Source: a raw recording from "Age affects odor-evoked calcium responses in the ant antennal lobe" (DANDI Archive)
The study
The authors image odour-evoked calcium in the antennal lobe of living clonal raider ants (Ooceraea biroi), comparing ants about two weeks old (nurse-like) with ants about two months old (forager-like). Five general odorants and two alarm pheromones were given at 3% or 48% in paraffin oil; solvent was also given.

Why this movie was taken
It is one trial of many in that collection, not chosen for what it shows. A 61-day-old worker receives 48% 4-methyl-3-heptanol, an alarm pheromone, triggered from 2.4 to 7.4 s. GCaMP6s in Orco-positive olfactory sensory neurons reports calcium in their axons in the glomeruli. Right lobe; up is lateral, right is anterior, though the picture may be rotated or mirrored. Top: mean of 4 planes 25-70 µm deep; bottom: 85-130 µm; glomeruli outside these planes are missed. Left: fluorescence, contrast set separately for each row. Right: dF/F against the first 3 volumes (dark grey none, brighter a rise, black a fall). Two-photon, 40 volumes 1.21 s apart, 0 to 47.18 s; 0.385 µm per pixel. Planes are aligned in x and y only: depth shifts can cause flicker or mottling, and bleaching slow dimming.

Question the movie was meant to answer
Does calcium in the imaged glomeruli change around the odour period in this older ant, and if so where, when and for how long?

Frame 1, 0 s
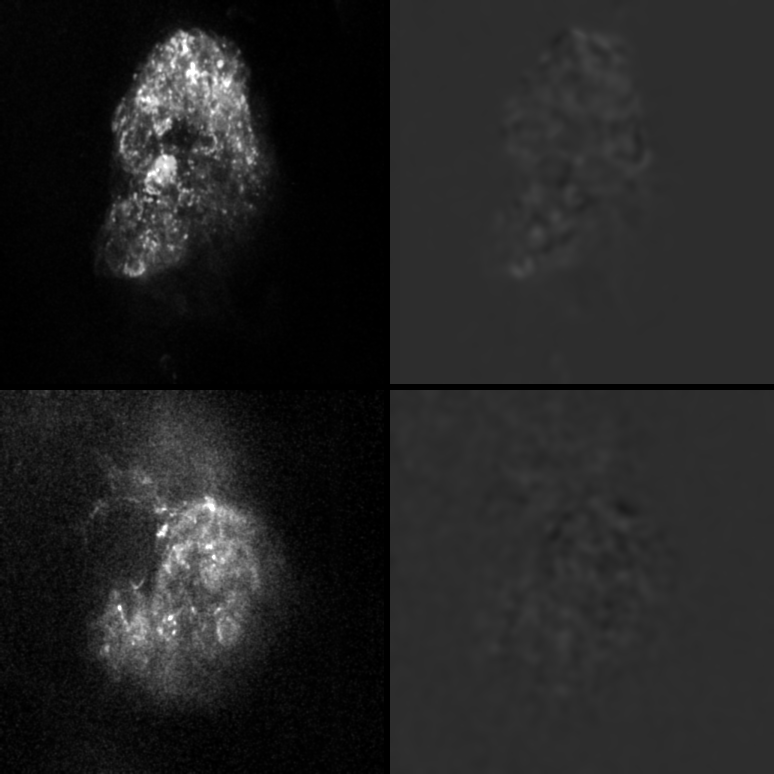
The axon terminals of olfactory sensory neurons fill this antennal lobe, the ant's first smell centre, and no odour has yet been given. Each neuron's cell body sits in the antenna, where an odorant receptor paired with its co-receptor Orco forms an odour-gated cation channel. Spikes travel down the axon and open calcium channels in its terminals, releasing transmitter onto projection neurons and local interneurons. Terminals of neurons tuned alike converge in a glomerulus, so the pattern of active glomeruli represents the odour. Clonal raider ants have about 500 glomeruli, and earlier work in this species found that alarm pheromones activate only a few. This trial asks whether 4-methyl-3-heptanol still drives calcium entry in a forager-aged worker.

GCaMP6s already outlines the packed terminals, including one bright glomerulus in the shallower planes, but resting brightness mixes reporter level, axon density and basal calcium, so it does not mark activity. The rounded dark area in the deeper planes lacks labelled axons; it is probably Orco-negative tissue, a tract or a trachea. The dF/F shows only faint mottling, but this volume is one of the three that define the baseline, so flatness here is partly built in and cannot prove that every neuron is silent.

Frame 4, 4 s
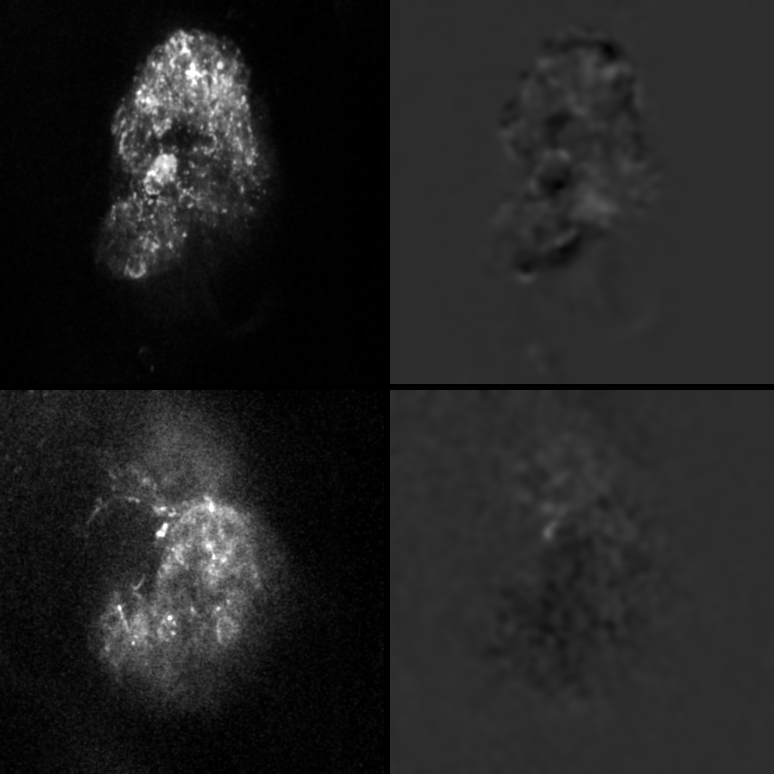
The lobe has probably shifted slightly in depth just after the odour trigger, and no glomerulus shows a convincing calcium rise yet. The volumes through 2 s agree closely with one another, which gives a steady, if short, baseline. By 4 s, about 1.2 s after the trigger, the dF/F shows falls and rises side by side along tissue borders: the bright shallow glomerulus has a dark core with a lighter rim, and the nearby medial edge of the lobe darkens in a crescent. Calcium entry should instead fill a glomerulus. A faint arc beyond the lobe also brightens, as if another depth had come into view. Haemolymph pressure or muscle contraction could move the brain this way, perhaps as the ant reacts to the stimulus, but one volume cannot show that.

One weak, diffuse rise of nearly 20%, medial and anterior to the bright glomerulus, could be early calcium entry, but motion explains it equally well. In the deeper planes, intense puncta beside the axon-poor area brighten by about 20% while the central and medial tissue dims slightly, a mixture that fits a depth shift better than inhibition of particular terminals. A real response should persist and take on a glomerular outline.

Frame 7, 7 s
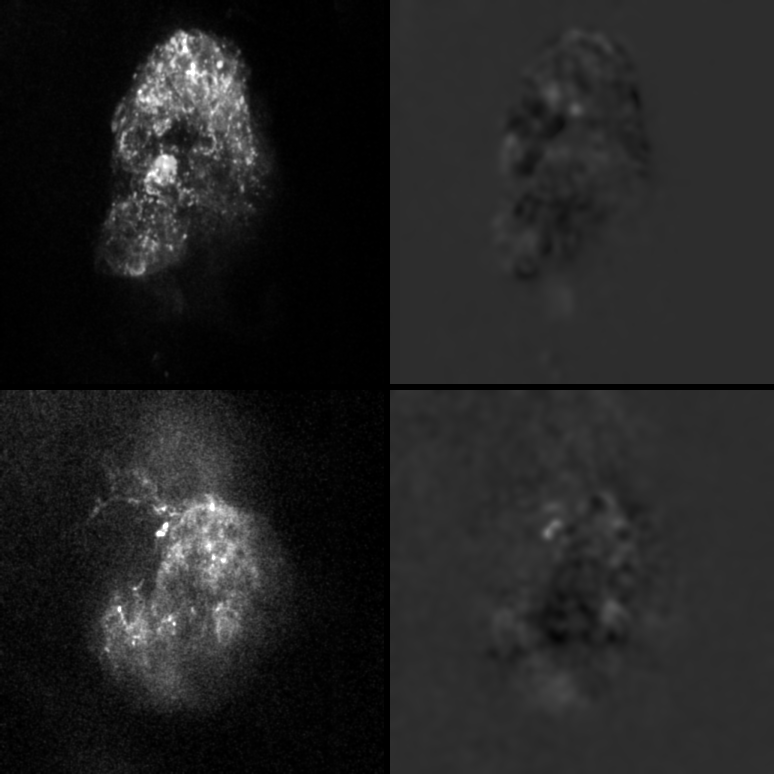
Most labelled terminals still show no convincing calcium rise, although the odour trigger is nearly over. The weak rise medial and anterior to the bright shallow glomerulus fades and has become a slight fall by 7 s. It never took on a glomerular outline, so early calcium entry there now looks less likely. Falls also move from place to place between volumes, which fits a brain still shifting in depth; suppressed terminals should keep their location.

One deeper glomerulus, near the anterior edge, deserves watching: a compact rise at the lateral end of its ring of terminals is barely present at 6 s and reaches nearly 20% at 7 s, while the rest of the ring hardly changes. That could be pheromone-driven calcium entry, but it does not fill the glomerulus, and other patches brighten around a darkened centre in the same volume, so a new depth coming into view is equally plausible. The small bright rise beside the axon-poor area comes and goes on intensely labelled puncta, so it is probably motion. Sustained brightening of the anterior glomerulus would favour a response, possibly delayed by odour delivery.

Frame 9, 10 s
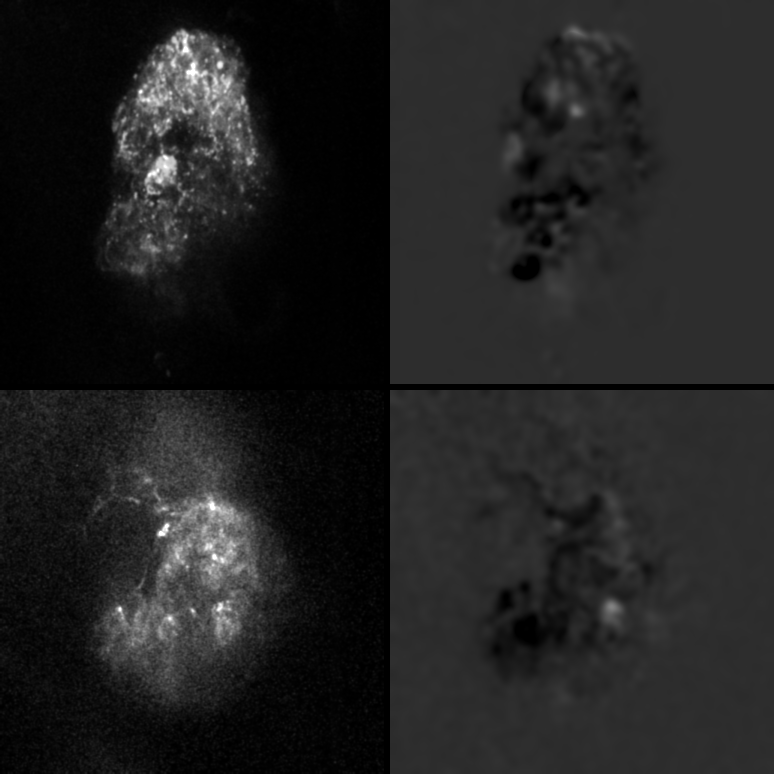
The anterior glomerulus in the deeper planes is now the best candidate for a pheromone response. The compact rise at its lateral end strengthens from about 20% at 7 s to 32% at 8 s and 38% at 10 s, about 2.3 s after the trigger ended, while the tissue around it changes differently. If the rise is real, Orco neurons of one tuning are probably still firing and admitting calcium, whether because odour lingers at the antenna or receptors shut off slowly; GCaMP6s also decays slowly, so the signal can outlast the spikes.

Motion is not excluded, because the brain apparently shifts further between 8 and 10 s. The medial shallow lobe and posterior-medial deep tissue darken abruptly, bright puncta and part of the medial rim fade, and the fine processes around the axon-poor area become fainter. Presynaptic inhibition could lower terminal calcium, but would not remove so many landmarks at once. Two small lateral rises in the shallow planes also persist, one of them as strong as the deep candidate at 8 s, but each lies against a fall, so they remain ambiguous.

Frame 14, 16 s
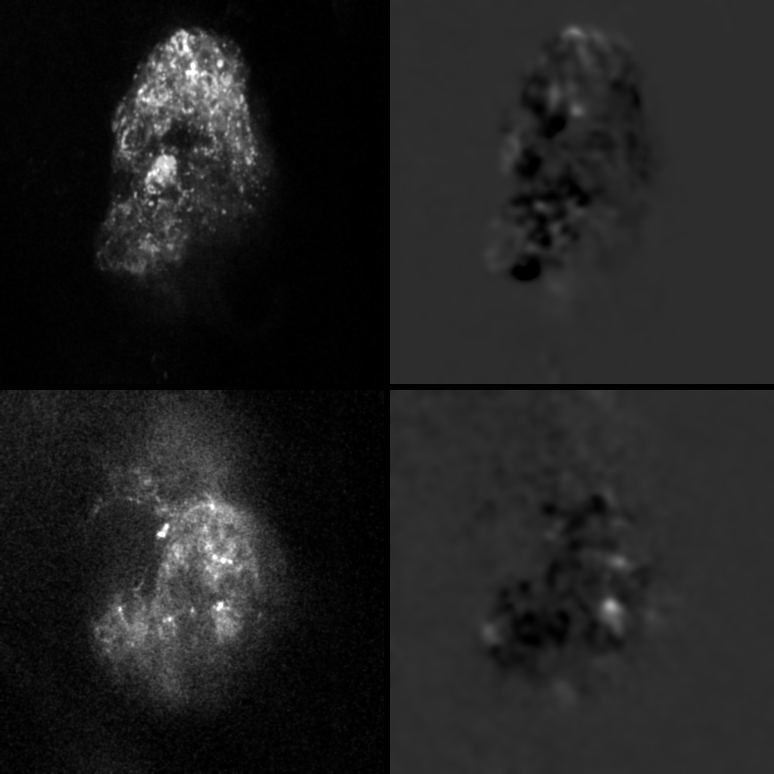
The anterior deep glomerulus strengthens its signal in a second step between 13 and 16 s, from nearly 40% to almost 60%, about 8 s after the trigger ended. GCaMP6s usually decays within a few seconds after brief firing, so a calcium origin would require continued entry, probably from odour lingering at the antenna or slowly deactivating receptors. But the rise, about 6 µm across, has stayed at the glomerulus's lateral end, where an intensely labelled punctum has brightened; the core has gained less, and the rest of the ring has scarcely changed. Such a local, late gain also fits a lasting change in depth, so persistence alone does not settle the case.

Other signals strengthen the motion explanation. A thin, fibre-like rise lateral to this glomerulus becomes clear by 12 s and ends in a bright spot at 16 s, while a small rise appears on the posterior edge beside darkened tissue. The posterior-medial fall eases at 12 s and then partly returns, and the fine process beside the axon-poor area remains fainter than before. A calcium response should eventually decay while these anatomical landmarks stay put.

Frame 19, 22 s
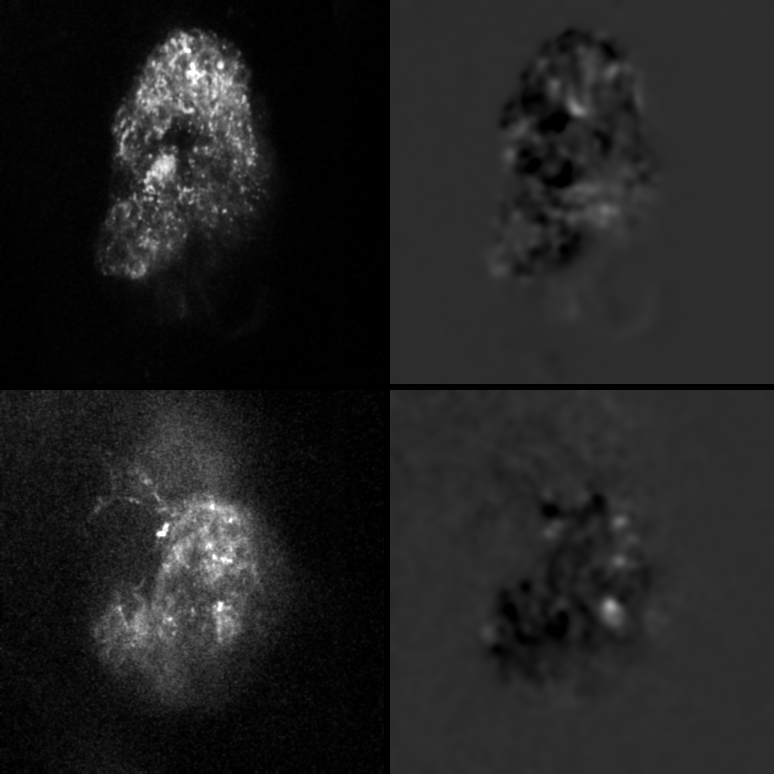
The shallow lobe has probably rocked in depth again, while the anterior deep glomerulus keeps its raised signal to 22 s, more than 14 s after the trigger ended. Its rise sits on a plateau near 55%, apart from a dip to about 36% at 19 s that recovers by 21 s. Calcium clearance would not reverse so quickly without renewed firing, so that dip is probably motion, but the plateau itself outlasts the shallow rocking, and the deep lobe as a whole looks much the same from volume to volume. This favours calcium over passing motion. But the rise still shows no clear decay and remains strongest around the bright lateral punctum, so a lasting depth offset competes with prolonged firing caused by lingering odour.

The shallow terminals reveal the rocking: the posterior-medial fall eases at 18 s, partly returns at 19-21 s, then largely clears. At 22 s a diffuse rise appears medial and anterior to the bright glomerulus as that glomerulus darkens, the lateral tip turns from rise to fall, and the faint arc beyond the lobe brightens. Much the same combination appeared at 4 s. Its return so long after the trigger makes the early rise there more likely motion than pheromone-driven calcium entry, though spontaneous firing cannot be excluded.

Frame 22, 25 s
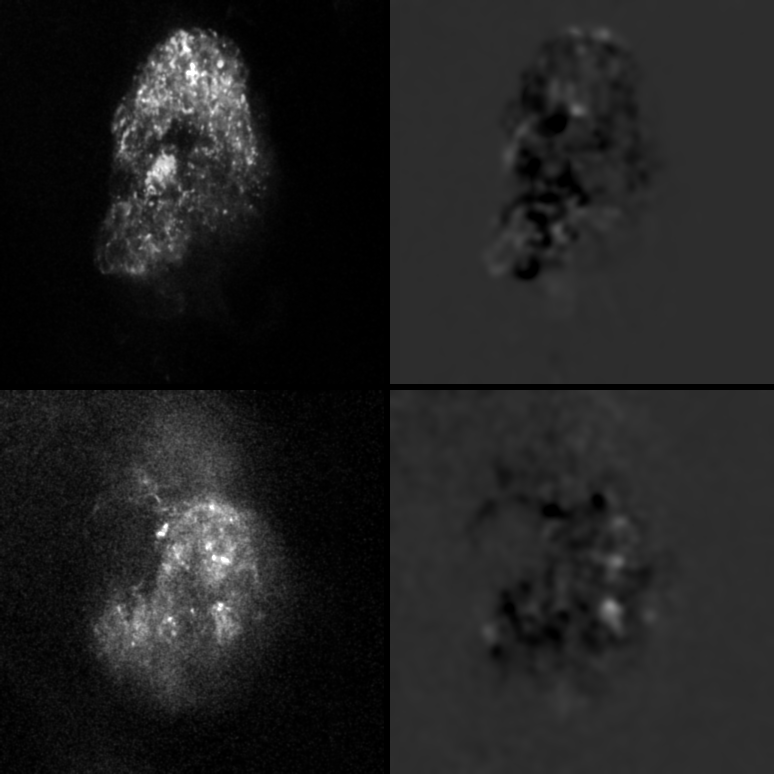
The shallow lobe has probably slipped back toward another depth between 23 and 24 s, because signals inside and outside the lobe changed together. The diffuse rise medial and anterior to the bright shallow glomerulus held at 23 s, then nearly vanished by 24 s as the faint arc beyond the lobe dimmed. The arc is not part of the glomerular tissue, so their shared timing strengthens motion over spontaneous firing; GCaMP6s in active terminals would also usually fade more gradually. By 25 s, falls spread through the central and medial shallow tissue beside small rises, the lateral tip regains a thin rim, and the fine process beside the deep axon-poor area fades into an arc-shaped fall.

The anterior deep glomerulus remains raised about 18 s after the trigger ended, but between 24 and 25 s its rise loses about a quarter of its strength as its lateral punctum dims. The deep lobe as a whole hardly changes in that volume. This could therefore be the start of calcium clearance, but a single step is not yet a convincing decay.

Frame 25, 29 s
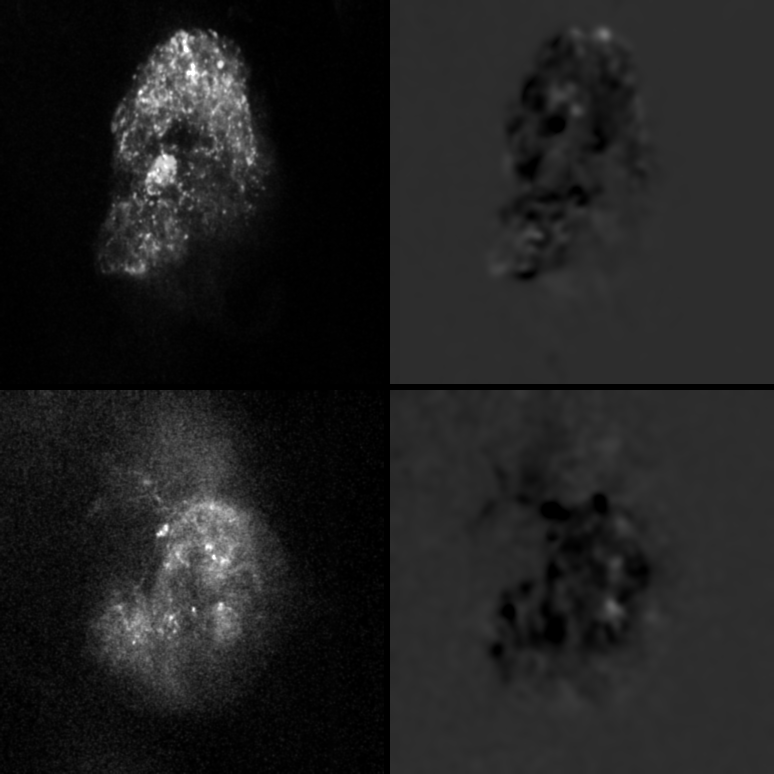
The deep anterior glomerulus holds a reduced rise at 27 and 28 s, a little under 50%, then loses more than half of it within one volume at 29 s, about 22 s after the trigger ended. The signal did not regain its earlier plateau before the drop, so slow calcium clearance that began near 25 s is possible, alongside a slow drift in depth.

The sudden drop at 29 s is probably motion, because most of the deep lobe darkens in the same volume. The diffuse rise lateral to this glomerulus, which had spread by 28 s, largely disappears, and several intense puncta dim or vanish, including the one at the glomerulus's lateral end. The fine process beside the axon-poor area, clearer at 28 s, also fades again. Presynaptic inhibition of many terminals could lower calcium, but would not make a fine process and puncta come and go together.

In the shallow planes the diffuse rise medial and anterior to the bright glomerulus and the arc beyond the lobe briefly return at 28 s, and the medial falls come and go, as in a rocking brain. A compact rise also strengthens at the lateral tip, so late that a link to the odour is doubtful.

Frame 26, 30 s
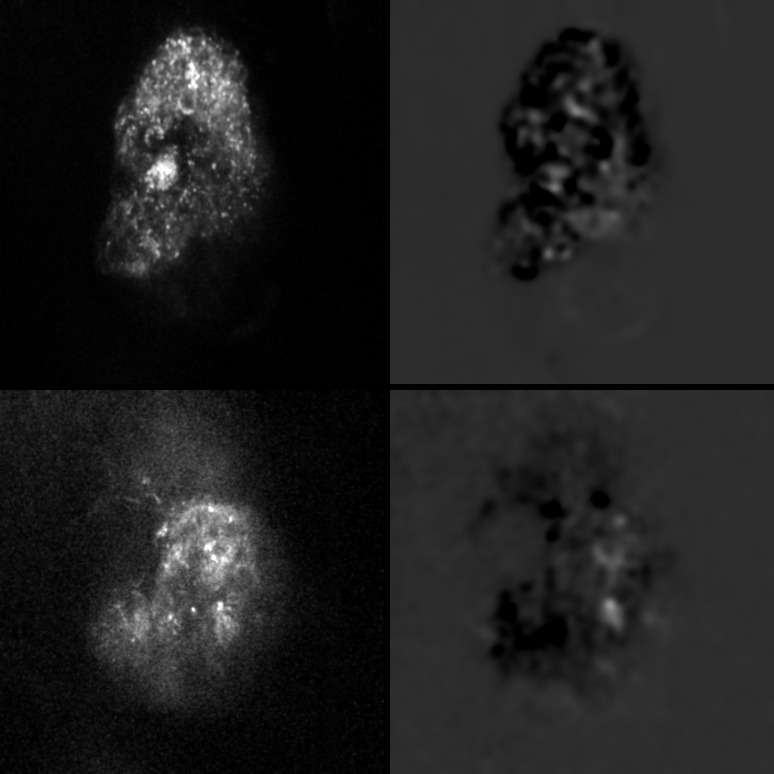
The brain has probably made its largest swing in depth so far, and the deep anterior glomerulus regained its signal with that movement. Its compact rise, broken up at 29 s, is whole again at 30 s, about 23 s after the trigger ended, and its lateral punctum is bright once more. A branched rise lateral to it reappears in the same volume, while the posterior-medial falls merge. A new burst of firing could raise GCaMP6s this quickly, but it would not explain why puncta and neighbouring tissue return together.

The shallow planes support motion: about half of the labelled lobe falls sharply, and its fine pattern matches no earlier volume well. A diffuse rise medial and anterior to the bright glomerulus, the faint arc beyond the lobe and a fall at the lateral tip come together, a combination resembling 22 s but with far more of the lobe altered. A small ring of labelled terminals also comes into view beside the dark central area. Widespread presynaptic inhibition could lower calcium, but would not reveal new anatomy.

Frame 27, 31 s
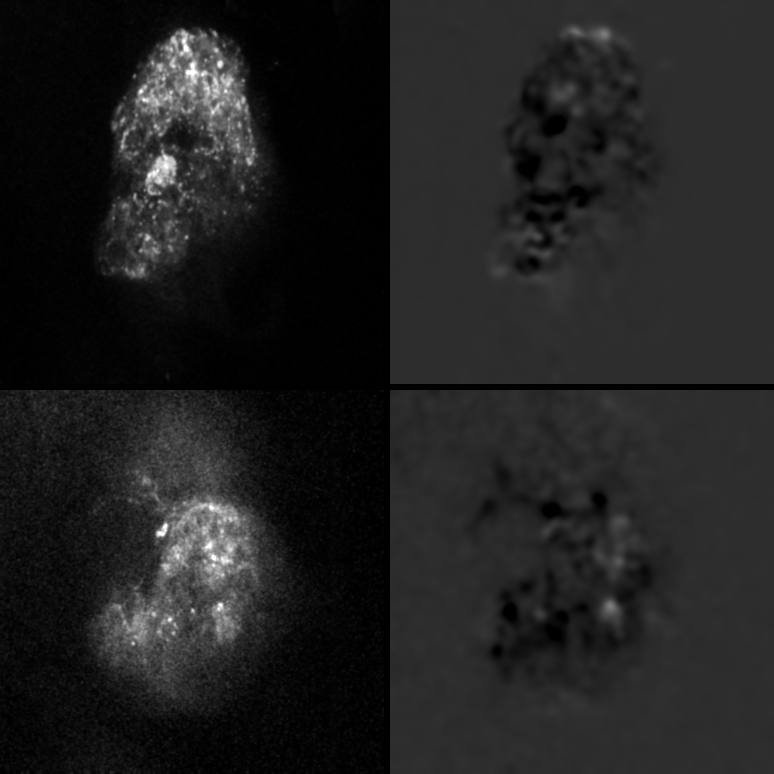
The brain has probably swung back from the depth it reached at 30 s, because signals across the shallow lobe reverse within one volume. The diffuse rise medial and anterior to the bright glomerulus disappears with the faint arc beyond the lobe, the lateral falls ease, and the lateral tip turns from a fall to a thin bright rim. The small ring of terminals beside the dark central area is also lost, while the bright glomerulus looks more compact. Release from presynaptic inhibition could restore calcium in lateral terminals, but would not remove the ring or arc.

The deep anterior glomerulus stays raised about 24 s after the trigger ended, but its rise shrinks toward the lateral end. The posterior-medial falls break into small spots, and an intense punctum appears at the border of the axon-poor area, so this shrinkage is not clean evidence of calcium clearance. No glomerulus shows a new, convincing calcium response.

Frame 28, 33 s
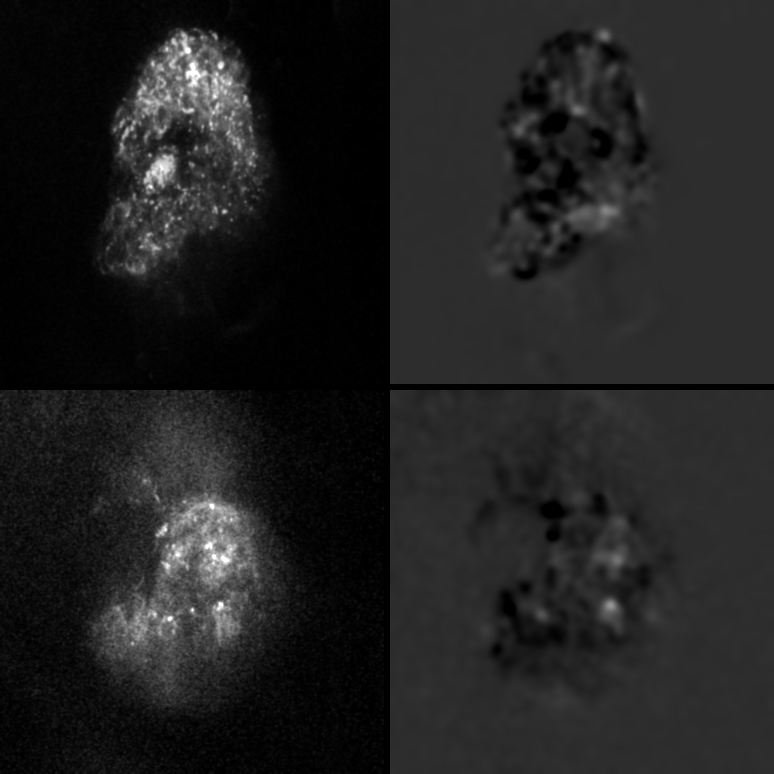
The brain has probably rocked back toward the depth seen at 22-23 s, rather than any glomerulus beginning a new response. The shallow terminals medial and anterior to the bright glomerulus regain their diffuse rise, now as a stronger band, just as the faint arc beyond the lobe brightens and the lateral tip loses part of its bright rim to falls. Spontaneous firing could raise GCaMP6s in that band, but would not brighten an arc outside the glomerular tissue. The bright glomerulus also looks looser and more granular, as if sampled at another level.

In the deeper planes, the intense punctum beside the axon-poor area dims sharply. The anterior glomerulus remains raised about 25 s after the trigger ended, and its rise is fuller again after narrowing at 31 s. That rebound argues against steady calcium clearance; its size seems to vary with depth, although motion alone may not explain why some rise persists at both depths.

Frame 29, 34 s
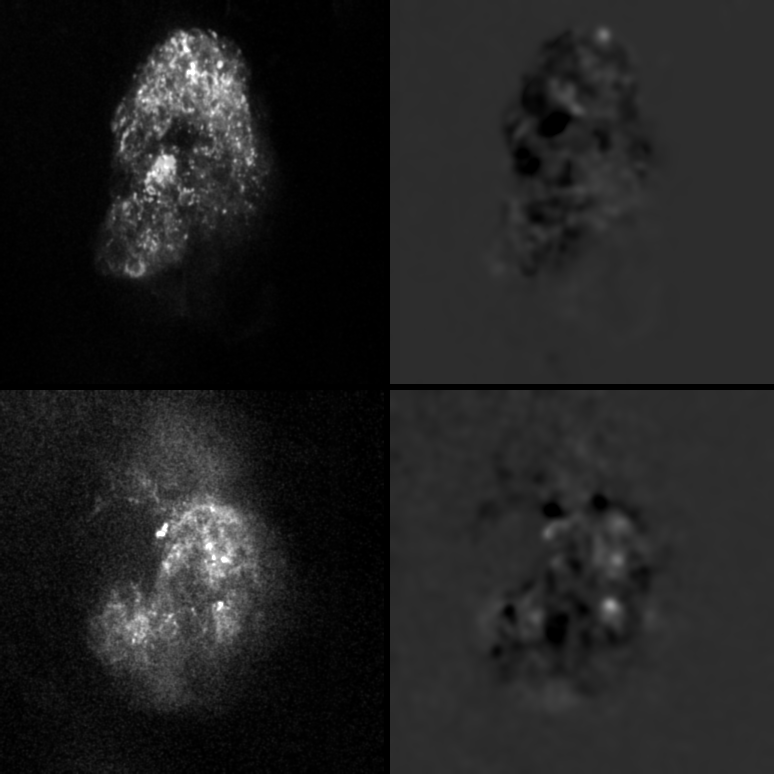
The brain has probably swung back toward the depth seen at 31 s, and no glomerulus starts a convincing calcium response. The strong band medial and anterior to the bright shallow glomerulus nearly vanishes within one volume, while the arc beyond the lobe fades, many shallow falls ease and a compact rise persists at the lateral tip. GCaMP6s would usually clear more slowly if firing had simply stopped in the band, and a change in firing would not also reshape the surrounding anatomy. The bright glomerulus looks more compact again, and in the deeper planes the intense punctum beside the axon-poor area reappears, as at 31 s.

The deep anterior glomerulus remains raised nearly 27 s after the trigger ended, still strongest at its lateral end. Its persistence through another swing means this reversible rocking alone does not explain it. A lasting depth offset still could, and without clear decay, prolonged pheromone-driven calcium entry remains unproven.

